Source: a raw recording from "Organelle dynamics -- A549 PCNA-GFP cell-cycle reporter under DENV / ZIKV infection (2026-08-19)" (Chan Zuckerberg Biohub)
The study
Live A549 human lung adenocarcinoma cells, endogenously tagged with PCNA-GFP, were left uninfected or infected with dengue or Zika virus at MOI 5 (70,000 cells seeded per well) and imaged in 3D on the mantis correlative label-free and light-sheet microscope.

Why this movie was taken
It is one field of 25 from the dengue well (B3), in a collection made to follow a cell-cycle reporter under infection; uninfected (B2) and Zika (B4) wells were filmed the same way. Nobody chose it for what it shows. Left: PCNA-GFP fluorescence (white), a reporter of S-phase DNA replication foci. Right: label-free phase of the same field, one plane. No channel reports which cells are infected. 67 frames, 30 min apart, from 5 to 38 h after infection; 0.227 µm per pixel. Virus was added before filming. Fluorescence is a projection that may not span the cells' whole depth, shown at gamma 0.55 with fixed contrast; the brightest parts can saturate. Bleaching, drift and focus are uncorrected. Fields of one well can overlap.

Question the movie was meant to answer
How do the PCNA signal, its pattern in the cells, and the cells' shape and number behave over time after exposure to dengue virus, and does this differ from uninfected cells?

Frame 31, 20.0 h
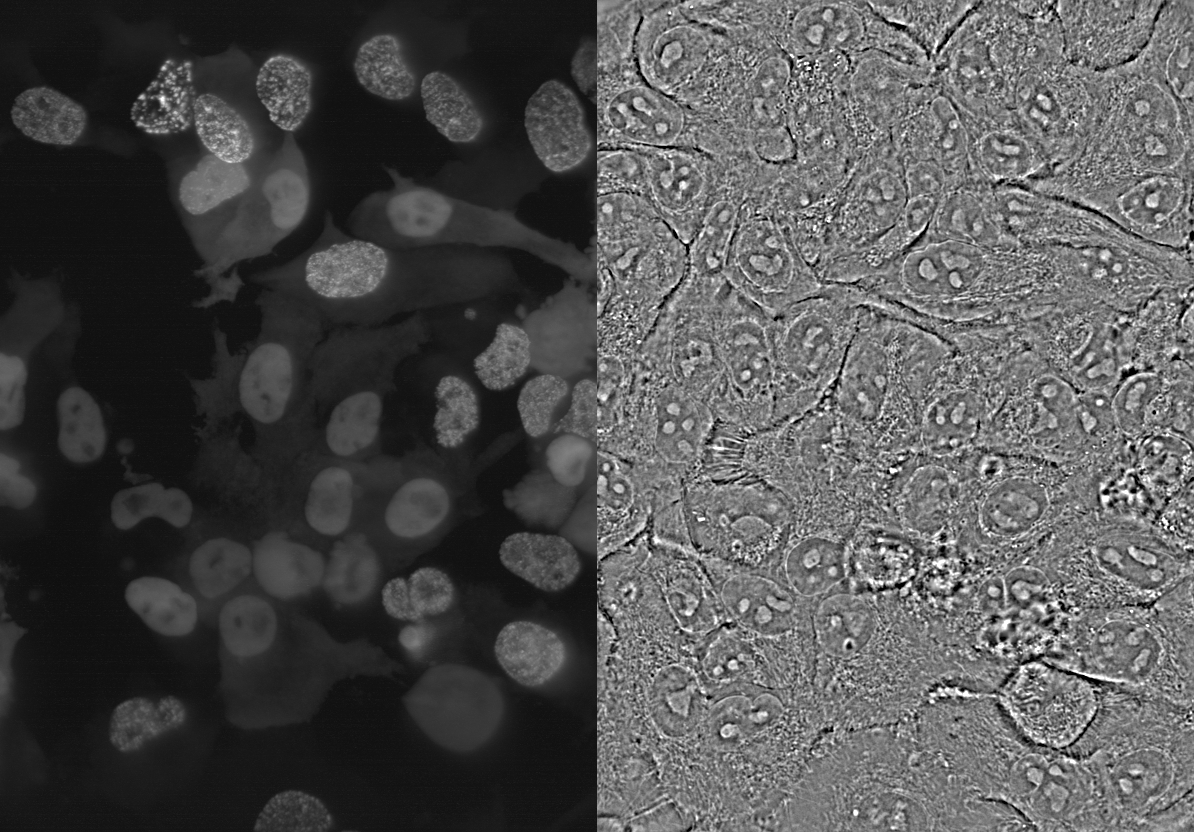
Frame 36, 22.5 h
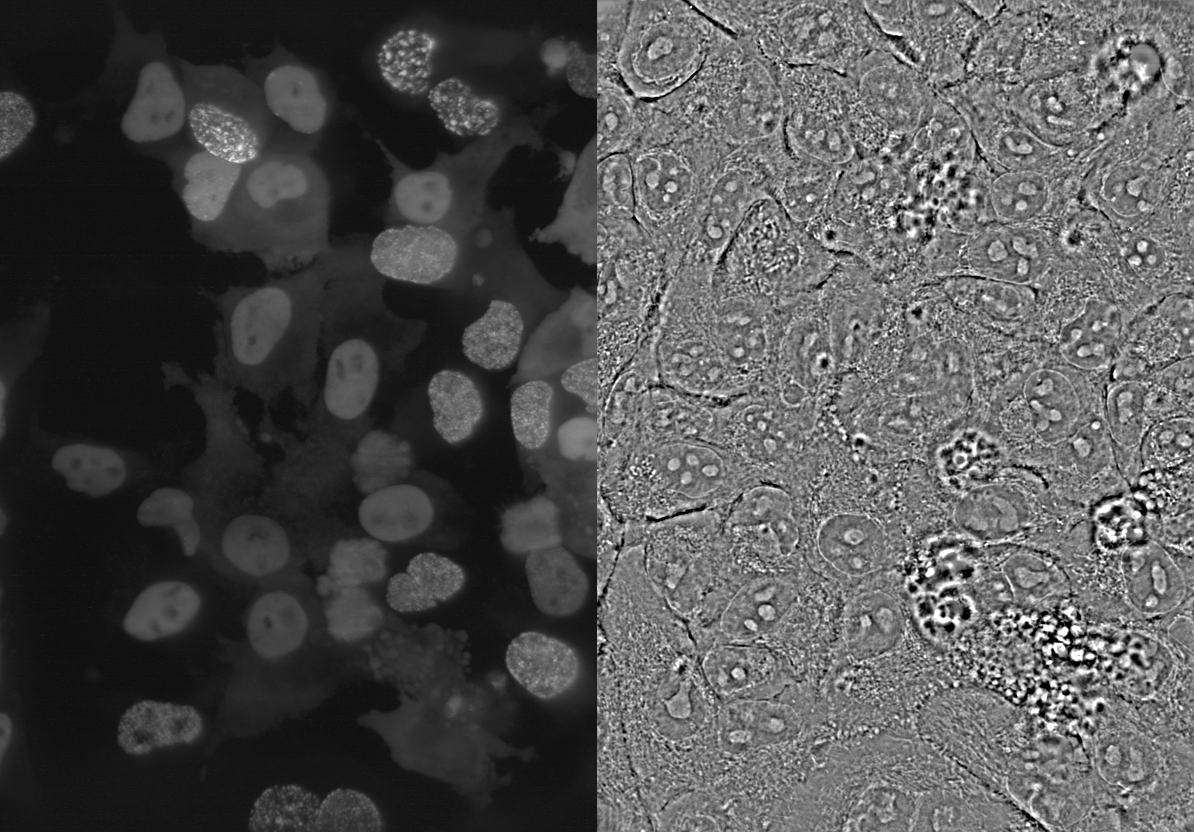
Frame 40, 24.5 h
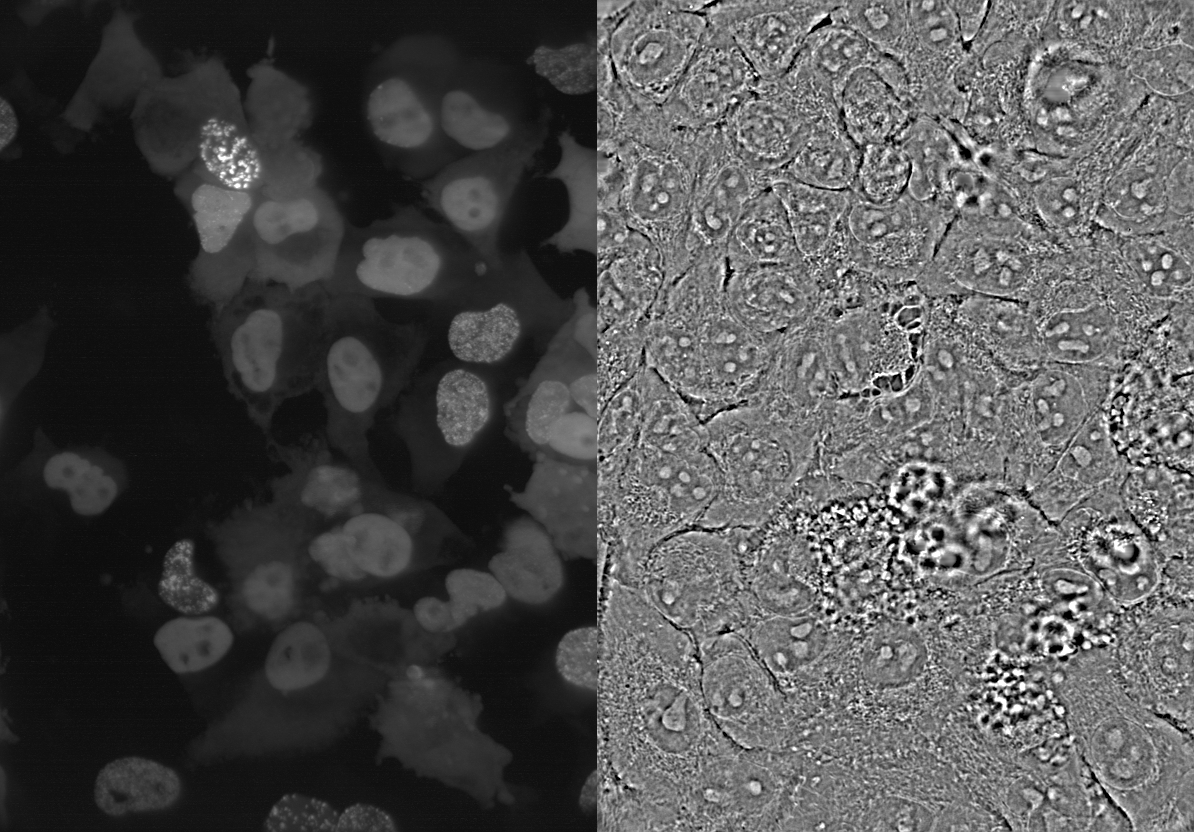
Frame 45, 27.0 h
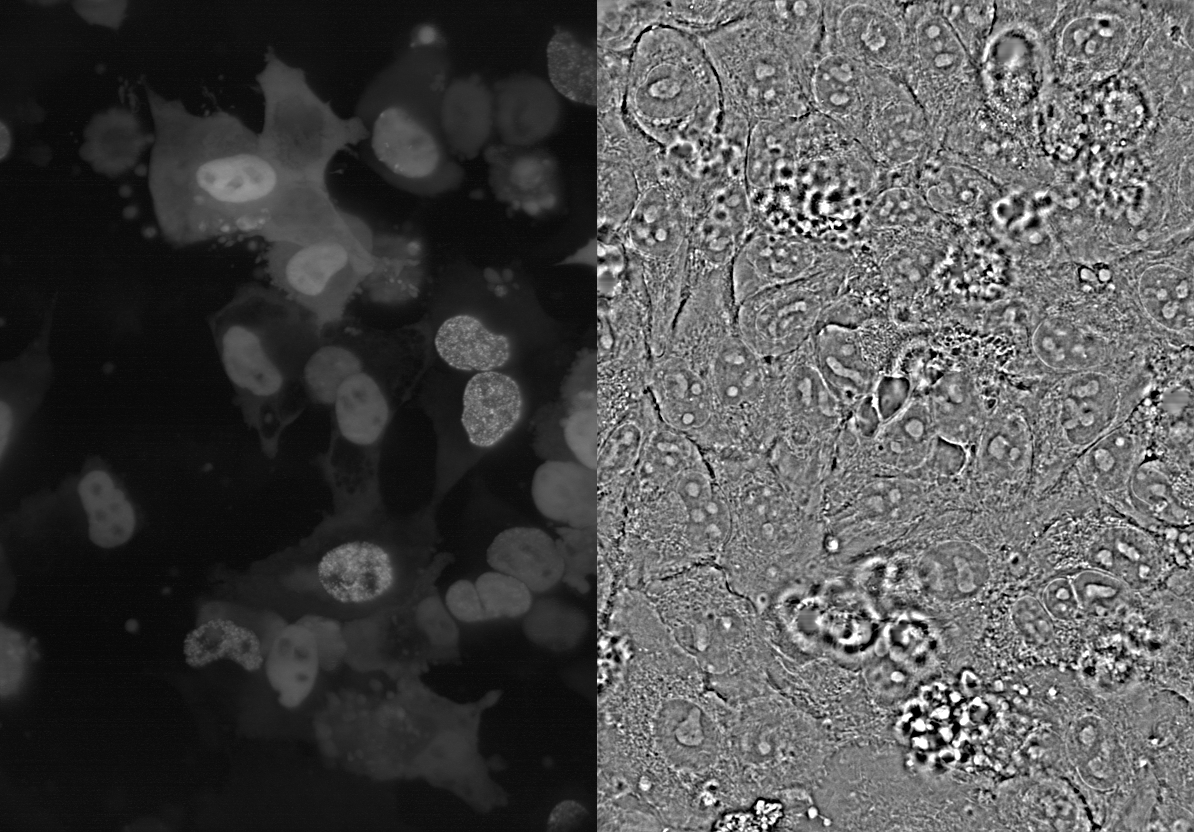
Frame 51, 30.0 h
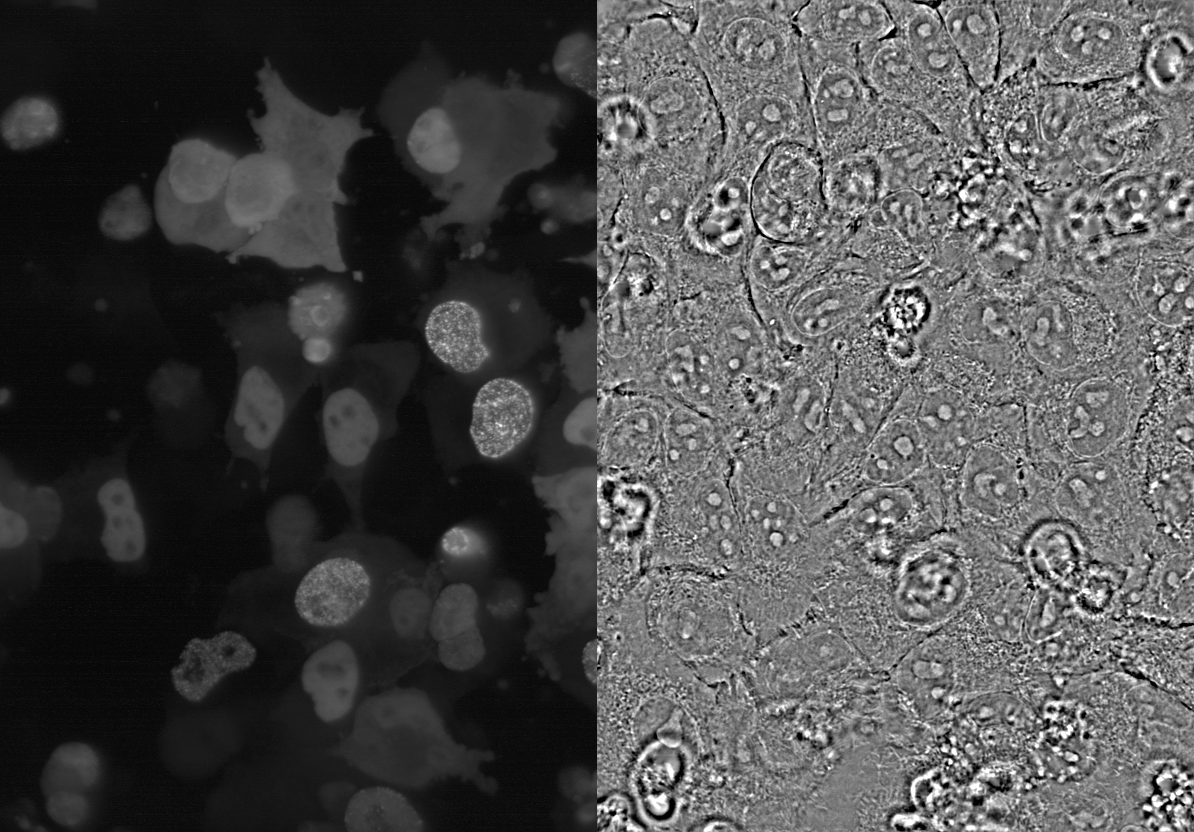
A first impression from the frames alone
Sister cells repeatedly die close together in time. Seen: the bean-shaped cell's two halves turn granular together around 20.5 h; the slow large cell's daughters shrink at about 24.5 and 25 h, some 10 h after birth; the central sisters both shrink by 31 h, about 14 h after birth. The last two pairs showed no foci since birth. Known: sister similarity in apoptosis timing is reported for other cell types and stimuli. Inference: inherited infection load, damage or protein levels could time death. The slow large cell and the central mother were also the two with G2 near 5 h, which hints at damage carried from the mother into a G1 that never ends.

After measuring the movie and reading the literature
Sister cells often die hours apart under dengue
In four fields of one dengue-exposed well, both sisters died within about two hours of each other in 7 of the 16 sister pairs with any death, more than shuffled partners gave in the pooled fields but not clearly so outside the field where it was first noticed, and in 5 of the 16 one sister outlived the other by at least six hours.

What speaks against it comes first. Of 16 sister pairs with a death, 9 did not die within 2 h: four died 3-6 h apart and five split, one sister outliving the other by at least 6 to 16.5 h. In the three fields that did not prompt the idea, 3 of 11 affected pairs were close against about 2 expected (P=0.23). The decisive comparison, distance-matched unrelated neighbours scored objectively, was not run, and no channel shows which cells are infected.

What is seen. The three named examples hold. The slow large cell's daughters collapse at 24.5 and 25 h, about 10 h after birth. The two central sisters lose nearly half their nuclear area in the same frame, 31 h. The bean-shaped cell's halves collapse within half an hour of separating, one failure at the end of division rather than two deaths.

Is it more than chance? In four fields of one well I could follow 22 pairs. Eleven lost both sisters, median lag 2 h. Seven died within 2 h, against 2.25 with partners shuffled within a field and 4.0 shuffled within birth blocks (P=0.0007, 0.007); mean lag, which needs no cut-off, gives P=0.004 birth-blocked. The cut-off was chosen after seeing the lags, two pairs lie on it, and scoring was by eye. Whether both sisters die is not more alike than chance once birth time is partly held (P=0.13).

Could the images produce it? The projection can hide or merge overlapping nuclei and so mislink sisters in crowds (D, E and 0121 most exposed); 30-min sampling makes 0.5 h the finest lag. The black level falls near f40, close to the large cell's daughters' death, but these also turn granular in phase, as do the bean halves. For the central pair the evidence is mainly fluorescence. Phase was not checked pair by pair elsewhere. Only 4 of 25 dengue fields were read. High-contrast phase area reaches 7.5-10.1% at 38 h in these dengue fields and 0.4-1.1% in uninfected ones.

Why. Shared state from the mother is the likeliest cause (about 50%). One cluster favours it over place: two sisters die while a touching unrelated cell replicates and survives. But unrelated cells in 0121 also die together. Virus load and damage are untested. The long-G2 idea meets four counterexamples but was not counted systematically.

Known. Sister similarity in death is established in this same cell line under a toxin (PMC6039982), under vincristine (PMC6303304) and TRAIL (PMC3343095). Only the dengue-exposed setting is new.

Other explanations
Neighbourhood or local wave of death: about 25%. Not excluded. For: sisters usually touch, and unrelated cells in 0121 die together (two unrelated cells at f44-45). A rough reading of the sheets put the nearest non-sister's death within 2 h in about 3 of 16 cases against 7 of 16 for sisters; no script computed this, it was not blinded, and the difference is too small to separate them, so it is not a test. Against: the cell touching D, and a nucleus beside A, lived on.
Shared birth time or cell-cycle age: about 15%. Birth-blocking raises the expected close deaths from 2.25 to 4.0; blocks of up to three pairs hold birth time only loosely.
Chance, reader's choice, or my choice of cut-off and pairs: about 10%. The other three fields alone give P=0.23 (close deaths) and 0.086 (mean lag).
Shared cytoplasm: possible for 0008 pair 49/14 (f41-42) and the bean cell.
Maternal G2 damage carried into an endless G1: not tested systematically. Both long-G2 mothers noted (about 5 h; A, B) had daughters dying without S, but so did four short-G2 mothers (about 2-3 h; D, E, P2, Q2), picked as counterexamples and timed by eye; in F one sister entered S at f38 and the other not by f67.

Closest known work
Nearest, opened: PMC6039982. Same cell line, A549, lineage-tracked under yessotoxin: sisters tend to die by the same mode, life spans of sister pairs that both died are compared (Fig. 14 by its caption). Differs: toxin, not virus; no replication reporter. What is left as new here is only the setting, a dengue-exposed culture, with the cause unmarked.
PMC6303304 (opened): leukaemia cells under vincristine, sister time-to-death r=0.54; r=0.05 for unrelated cells in the synchronised population. Differs: suspension cells, drug.
PMC3343095 (opened): states that TRAIL death time and probability are highly correlated in newly born sisters and decorrelate over hours to days. Differs: ligand. The wide lags here would fit such decay, but decay was not measured.
PMC5364389 (abstract only): S-phase damage raises p21 in mother G2 and daughter G1; the known basis for the reader's G2 idea.
PMC9640912 (abstract only): live single-cell dengue reporter; abstract mentions no sister comparison. Three searches found no report of sister death timing under virus; the search covers titles and abstracts only.

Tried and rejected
Automatic tracking fragmented at divisions, crowding and death and served only as labels; the area trace failed for D and was unstable for A's upper daughter. Correlation of age at death (r=0.94) is rejected as evidence: later-born cells cannot reach old ages and pairs share birth time. Pairs left out as uncertain or lost at the edge: main kidney-shaped cell, left-edge and bottom pairs; 0041 mothers 3, 10, 19, 23, 25, 32; 0121 mothers 1, 96, 121; 0008 mothers 3, 9, 27. Inclusion and death times were by eye, not blinded. Zoom checks covered main, P2, Q1-Q4, R4 and R7; the other pairs rest on labelled sheets of every second frame. The shuffle treats pairs as independent although they share local conditions. Dengue field 0110 was not examined. The phase measure counts any high-contrast texture, including mitotic and rounded cells; it was also computed for 0053 and Zika 0091, which were on disk but not opened or viewed.

